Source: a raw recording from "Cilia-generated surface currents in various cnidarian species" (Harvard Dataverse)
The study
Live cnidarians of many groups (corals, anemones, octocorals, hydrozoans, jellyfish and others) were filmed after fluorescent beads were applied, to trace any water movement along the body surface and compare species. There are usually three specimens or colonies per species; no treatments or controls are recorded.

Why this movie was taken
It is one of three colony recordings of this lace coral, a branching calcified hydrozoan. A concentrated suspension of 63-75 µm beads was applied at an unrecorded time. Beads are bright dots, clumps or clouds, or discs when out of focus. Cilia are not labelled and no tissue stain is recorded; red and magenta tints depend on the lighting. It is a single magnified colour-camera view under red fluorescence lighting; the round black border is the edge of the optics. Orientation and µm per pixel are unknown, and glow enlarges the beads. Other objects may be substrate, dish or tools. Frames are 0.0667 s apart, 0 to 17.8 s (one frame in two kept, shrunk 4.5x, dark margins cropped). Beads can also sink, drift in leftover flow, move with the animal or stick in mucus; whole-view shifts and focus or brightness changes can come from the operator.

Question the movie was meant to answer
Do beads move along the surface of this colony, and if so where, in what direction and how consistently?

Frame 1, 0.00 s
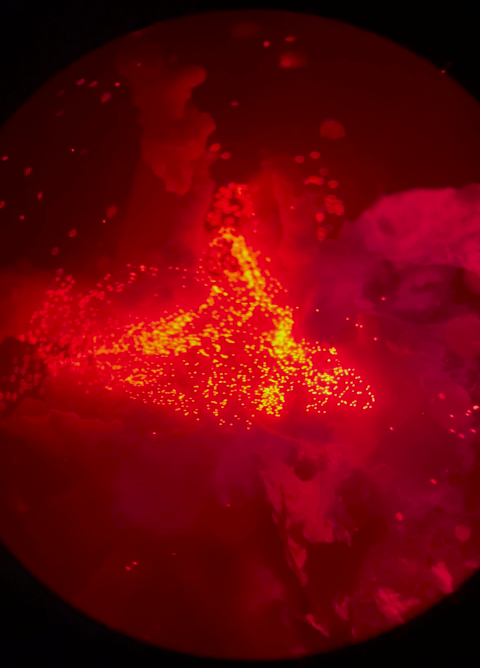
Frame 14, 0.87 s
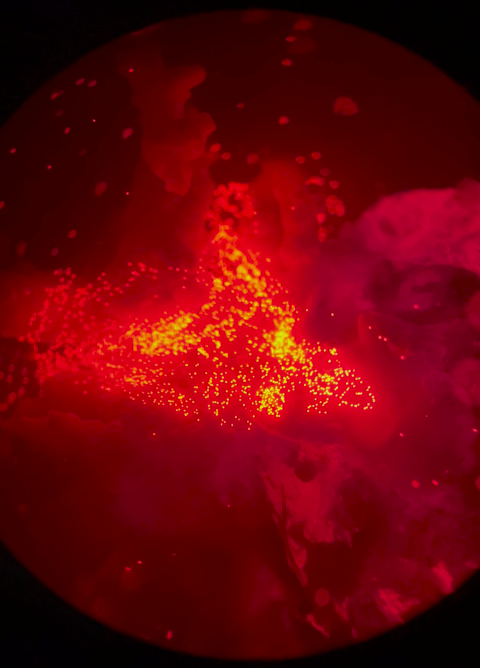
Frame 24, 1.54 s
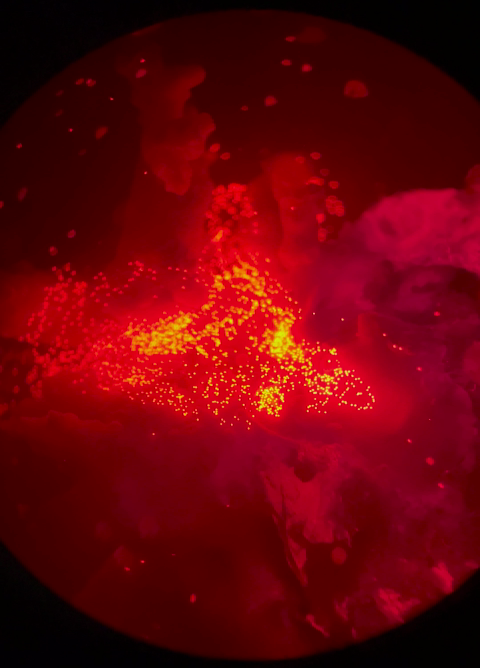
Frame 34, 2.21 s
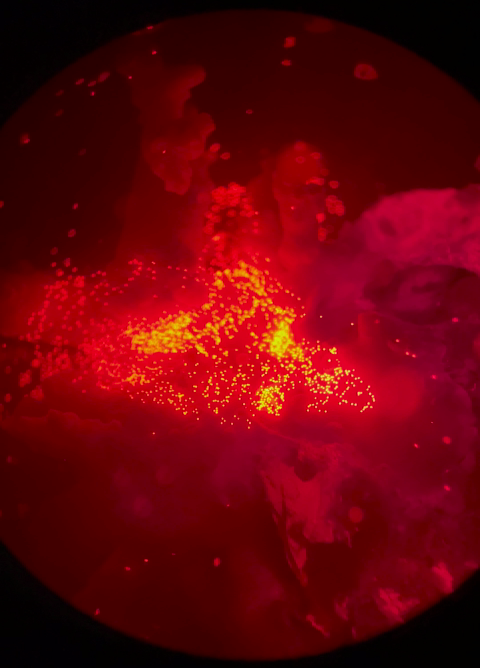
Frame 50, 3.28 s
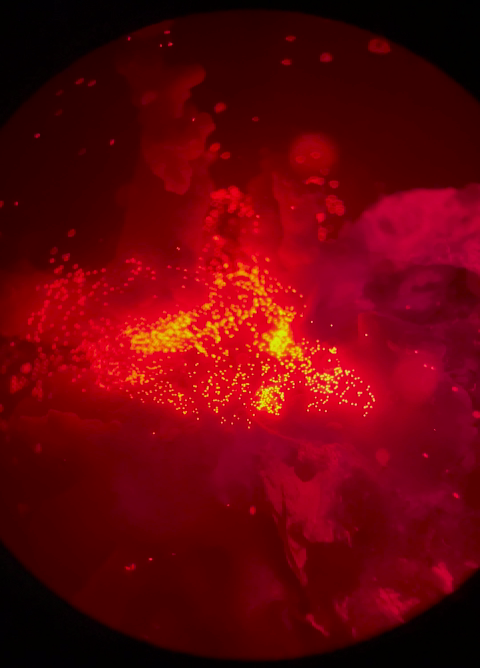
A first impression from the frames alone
Bead bed creeps steadily in one direction toward the junction, with almost no decay. Neighbouring beads move almost in step toward the junction patch in every interval examined, at about a quarter of a bead width per second and only a little slower at the end, while the fast losses elsewhere die out within about 4 s. The direction opposes the sideways drift of the visible water. Steady, local, collective movement is what a mucus bed pulled by cilia or by its own contraction would give. It could also be slow granular sliding. Free ciliary flow is normally much faster, so the beads may report transport of a loaded mucus sheet, which a search for fast surface currents would miss.

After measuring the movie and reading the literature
Tracer beads creep slowly across lace coral
On one living lace coral, all 16 beads followed for at least 10 seconds in a narrow strip slid slowly toward the same heap, against the sideways drift of the water; downhill settling is the likeliest cause but no test separates it from slow transport by the animal.

No test in the archive separates downhill sliding from transport by the animal: there is no dead skeleton, cilia block, inverted branch or slope measurement. The motion is seen; its cause is inferred.

Beads in a strip beside the outer lobe creep toward a bright heap at the junction. All 16 tracks lasting at least 10 s move more than 3 px that way, as do 38 of 40 shorter and longer tracks in net direction. Two stuck beads shift under 0.2 px, and block matching without bead linking agrees. Suspended matter drifts rightward, opposite in x.

The claim of almost no decay is partly right. Of 11 beads measured early and late, 9 slow, to about two thirds. The far strip halves, the near strip falls by about 30% and then holds. One block match cancelling the shake shows the near strip not slowing at all; another lag, which does not cancel it, shows slowing. The motion is not unique to the strip: the underside of the outer lobe persists too, and most moving beads in this bed go up-image.

Colony 2 has two patches creeping in different directions for about 20 s (28 of 30 and 19 of 19 tracks), and colony 1 one patch that nearly stops. On colony 2's downward patch only 8 of 14 beads slow, so slowing is not universal.

The strip narrows and runs faster near the heap, and neighbours change spacing. This argues against a rigid sheet and against uniform contraction, which predicts the reverse gradient. It suits a chute feeding a hollow, but view angle could distort the gradient. The Methods give a bead density of 1.090 g/cm3; free sinking would be about ten times the creep (inferred), so gravity suffices. Shaking is not the driver, since it fades about eightfold while the creep fades by about half or less. I put downslope settling at about 60%, cilia-moved mucus at about 15%, near-surface leftover flow at about 14%, contraction at about 8%. The steady near-junction speed counts against simple settling.

The nearest paper opened is the source, PMC13111671, which names this species and reports no surface currents in hydrozoans. The creep is not described in the passages read. Slow creep that ages is known in grain piles, PMC8222271, at far lower speeds. What is left as new is a measurement in three colonies of one species, not a mechanism. It neither supports nor overturns the paper's conclusion; a longer recording of the same beads on dead skeleton would.

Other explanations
1. Mucus layer moved by cilia (about 15%). For: direction held for 17 s, near-constant speed next to the junction, opposite to visible drift. Against: most regions slow, neighbours rearrange, the source paper scores hydrozoans as lacking surface currents. Not excluded.
2. Contraction of mucus or tissue toward the patch (about 8%). For: beads gather from below and the sides. Against: uniform contraction predicts faster motion farther away, the opposite is seen; beads above the patch do not converge. A contraction confined to the junction is not excluded.
3. Small eddy or leftover flow next to the surface (about 14%). For: early motion is faster; flow at the bed is unmeasured. Against: visible drift is about 13-15 px/s the other way and shows no decline.
4. Camera drift, shake, linking error or repeated frames (under 2%). Stuck beads, control window and block matching speak against it.

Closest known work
Nearest opened: PMC13111671 (opened): same dataset and species; says hydrozoans lack surface currents. Left as new: a measured slow, directional creep of the bead bed, not described in the passages read; cause open.
PMC8222271 (opened, passages): undisturbed grain piles creep and slow with time. Same: slow collective motion under gravity. Differs: dry grains at nm/s, so an analogy only.
PMC4366508 (abstract only): creep-to-flow transition in fluid-sheared grains; a flume.
PMC9473484 (abstract only): a sponge moves particle-trapping mucus against the feeding current; different phylum.
PMC13319206 (abstract only): ciliary flow in black corals; anthozoans.

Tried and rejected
Whole-view drift, repeated frames, linking error: rejected. Loose beads shown by the 1.5 Hz oscillation: rejected, stuck beads share it. Shake-driven creep: not supported, shake falls far faster. Uniform contraction: wrong gradient. One image direction in all colonies: not found. Blur as depth gauge: sign ambiguous. My first claim of clear decay throughout the strip was narrowed after checks. Runs that stopped on errors were redone in 19 and 33. Searches on stylasterid or hydrocoral mucus or cilia found nothing relevant.
Data limits: one projected view, shrunk 4.5x, every second frame, 18 s. Projection can distort speeds and the near-far gradient if the surface tilts, and cannot show downhill. It cannot make moving beads out of stuck ones. The strip outline was drawn after seeing motion.

